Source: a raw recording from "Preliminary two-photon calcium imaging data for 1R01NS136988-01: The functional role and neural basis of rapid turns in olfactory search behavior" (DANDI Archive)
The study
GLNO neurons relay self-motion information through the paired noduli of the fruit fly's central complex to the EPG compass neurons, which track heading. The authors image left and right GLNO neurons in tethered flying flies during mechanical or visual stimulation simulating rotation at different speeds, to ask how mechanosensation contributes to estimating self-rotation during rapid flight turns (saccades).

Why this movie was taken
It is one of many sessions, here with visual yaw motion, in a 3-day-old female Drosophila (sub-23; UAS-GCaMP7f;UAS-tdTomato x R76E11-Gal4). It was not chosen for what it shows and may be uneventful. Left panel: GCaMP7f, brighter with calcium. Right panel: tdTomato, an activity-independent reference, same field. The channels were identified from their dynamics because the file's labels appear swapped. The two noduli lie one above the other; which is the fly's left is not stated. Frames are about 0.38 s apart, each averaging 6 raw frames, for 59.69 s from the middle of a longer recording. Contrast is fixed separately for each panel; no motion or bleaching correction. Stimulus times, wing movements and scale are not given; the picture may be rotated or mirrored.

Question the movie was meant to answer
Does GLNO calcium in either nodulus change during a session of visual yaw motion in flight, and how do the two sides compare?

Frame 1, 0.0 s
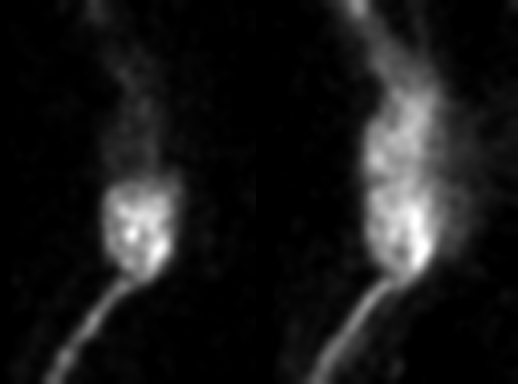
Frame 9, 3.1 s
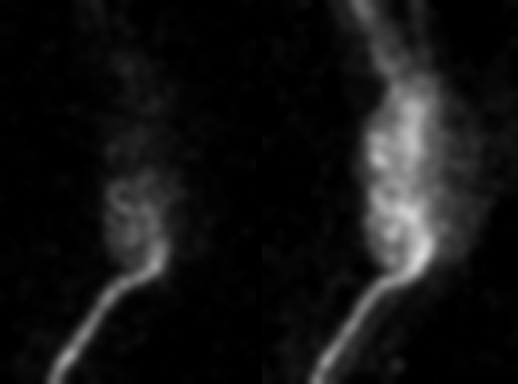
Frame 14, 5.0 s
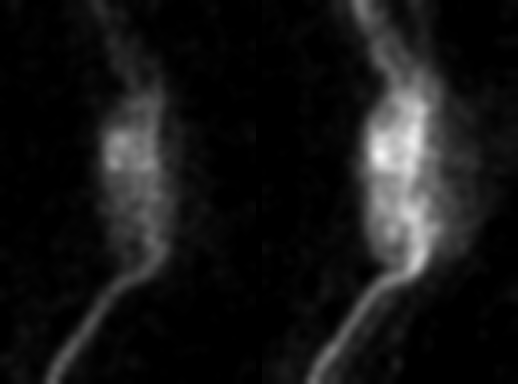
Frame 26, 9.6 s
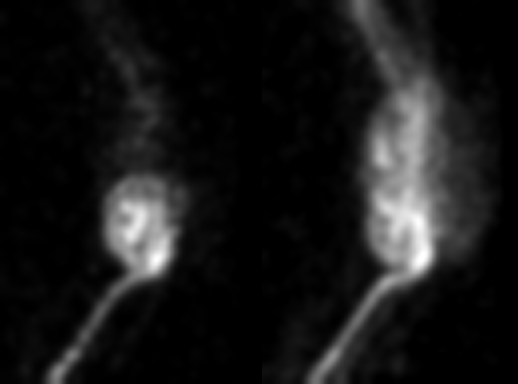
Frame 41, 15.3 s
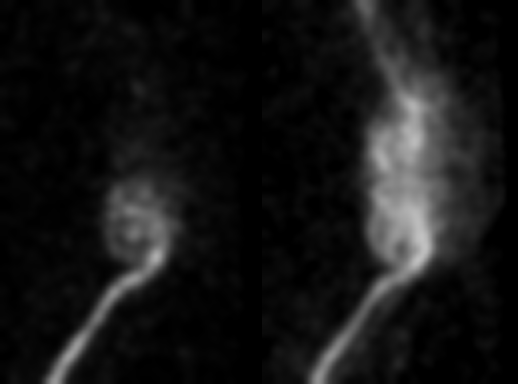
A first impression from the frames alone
Falls and lapses on either side seem to share one phase of a hidden cycle of about 4.2 s. The notes used only strong lower-side onsets to suggest a 4.2 s interval. Extending that grid from 17.2 s (0.4, 4.6, 8.8 ... 59.2 s) and placing the other noted transitions on it gives more structure. Lower falls at 3.1, 15.3, 18.7, 23.3, about 28, 35.6, 40.6 and 53.2 s lie about 1.5 to 2.7 s after a grid point. So do the upper lapses at 6.5, about 31.6, about 44.2 and 56.6 s and the lower dip at 11.1 s. Falls that end a bout and lapses that only interrupt one, on either side, thus fall in about the same part of the cycle. The weak lower rise at 36.3 s, an exception for the onset rhythm, lies where several upper rises occur. A drive lasting about 2 s followed by a pause or change, with varying direction, could produce this (inference). Long bouts would then be successive same-direction epochs. Dips at 42.1, 47.4 and 50.1 s do not fit, the events were chosen after the fact, and short bouts link their falls to their onsets.

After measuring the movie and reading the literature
Fly turn-sensing signals seem to replay a script
In one fly, activity swaps between the two noduli, and 30 seconds of this pattern reappears with the sides exchanged in a second session, so a repeated stimulus sequence, not yet checked against a stimulus log, explains it better than an internal clock.

The test that would settle this, comparing the traces with the stimulus and wing logs, cannot be run because neither is supplied. What follows is seen in calcium; its cause is inferred.

GLNO neurons carry turn information to the noduli, one population per side. Here the two sides alternate (r = -0.76). The first reader proposed that activity on either side ends or lapses at one phase of a hidden 4.2 s cycle. The thirteen chosen events do fall in the stated window, but only 9 of 29 automatically detected falls do, about the chance number (R = 0.13). Upper bouts end nearly opposite in phase to lower ones, and those seven endings were not listed. Held-out data from the same fly agree: 5 of 16. The common-phase claim is therefore selection.

A signed pattern may remain: switches toward the lower nodulus near the grid point, switches toward the upper about two seconds later. Shuffling bouts gives p = 0.002 here and 0.02 held out. A stricter null that keeps the spectrum gives 0.057 and 0.094, so this is suggestive only. The 4.2 s component is weaker than one near 12.5 s, and the strongest upper lapses follow the slower spacing.

The more informative result is in the sister session. The last 30 s here match the first 30 s of rec_16171159 with sides exchanged: r = -0.88, p = 0.002 under the strict null searched over lags, about 0.03 after allowing for 15 movie pairs. Removing both rhythms leaves -0.68, p = 0.007. Of 29 transitions, 17 coincide within half a second against about six by chance, and two of the three dips set aside as misfits recur. Against this, 12 of 29 have no partner, nor do 9 of 26 in the sister, the upper trace matches poorly at first (0.51), and the inversion is unexplained.

A preset sequence shown with opposite sign is the simplest reading. A self-generated rhythm is less likely but not excluded. The claim covers one pair of sessions in one fly. Among the other flies the 4.2 s band is raised in one of four.

Averaging to 0.38 s limits timing but would hardly create an irregular trace that returns inverted. tdTomato follows GCaMP (0.97, 0.89), so it is no independent control; the ratio gives the same match.

Turn-related flip-flopping of the noduli is known for P-EN neurons in walking flies (PMC5440168), and GLNO-to-PEN wiring is known (PMC9477501). New here is a probable GLNO case in flight, and a warning that rhythms in such clips may be the stimulus programme.

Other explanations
1. Endogenous turning rhythm or spontaneous steering, about 15%. For: alternation in all 6 movies including mechanosensory ones; no wing record; both sessions share 12 and 4 s power; a spectrum-preserving surrogate once reached 0.90. Against: the irregular part also matches (-0.68, p = 0.007) and 17 of 29 transitions coincide.
2. The reader's version, about 2 s of drive then a pause, falls and lapses on either side at one phase, about 5%. Against: 9 of 29 falls in window here, 5 of 16 held out. Its broader idea, an external schedule of varying direction, is kept above.
3. Chance or selection for the whole pattern, about 4%. Selection does explain the common-phase claim. For: whole-range p = 0.051 here and 0.045 in the joined trace; signed test p = 0.057 and 0.094 under the strict null. Against: the cross-session match.
4. Motion, focus, averaging or display artefact, about 1%. Frames average 6 raw frames (0.38 s), limiting timing to about that; this can hide fast events but would not make a seconds-long irregular trace return with sides exchanged (inference). A single plane could mix depth changes in: vertical shift correlates -0.57 with L minus U. Against: signs are opposite on the two sides and each neurite follows its own nodulus (0.86-0.88). The 60 s excerpt gives under five 12.5 s cycles, so periods are imprecise.

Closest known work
Nearest: PMC5440168 (passages opened): P-EN calcium in the two noduli 'flip-flops' with turns in walking flies; same structure and push-pull signal, but other cells, darkness, self-generated turns. PMC9477501 (passages opened): GLNO neurons give input to PEN neurons; anatomy. PMC6283239 (passages opened): R76E11 labels the gall/LAL to ipsilateral NO1 neuron; anatomy. PMC10175609 (passages opened): locust noduli columnar neurons tuned to yaw direction, GLNO/TN proposed to carry asymmetric turn input; other species and cells. Left as new: alternation in GLNO itself in flight, and one inverted cross-session replay. Only passages and abstracts in open-access papers were searched.

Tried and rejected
Common-phase falls: rejected. Aligning sessions by raw frame number: expected lag 37 frames gives r = +0.54, opposite in sign to the best match at -77, so a sequence would not start at the same raw frame. One stimulus shared by all flies: not established. Simple 12.5/25.3 s loop: 0.57 and 0.70 here but 0.27 and 0.28 in rec_16171159. Image flip as the cause of the inversion: not favoured, not excluded. Replay of sub-second detail: not shown. Signed phase as an established effect: downgraded after the spectrum-preserving null. A check was a failed script, rerun as a check.

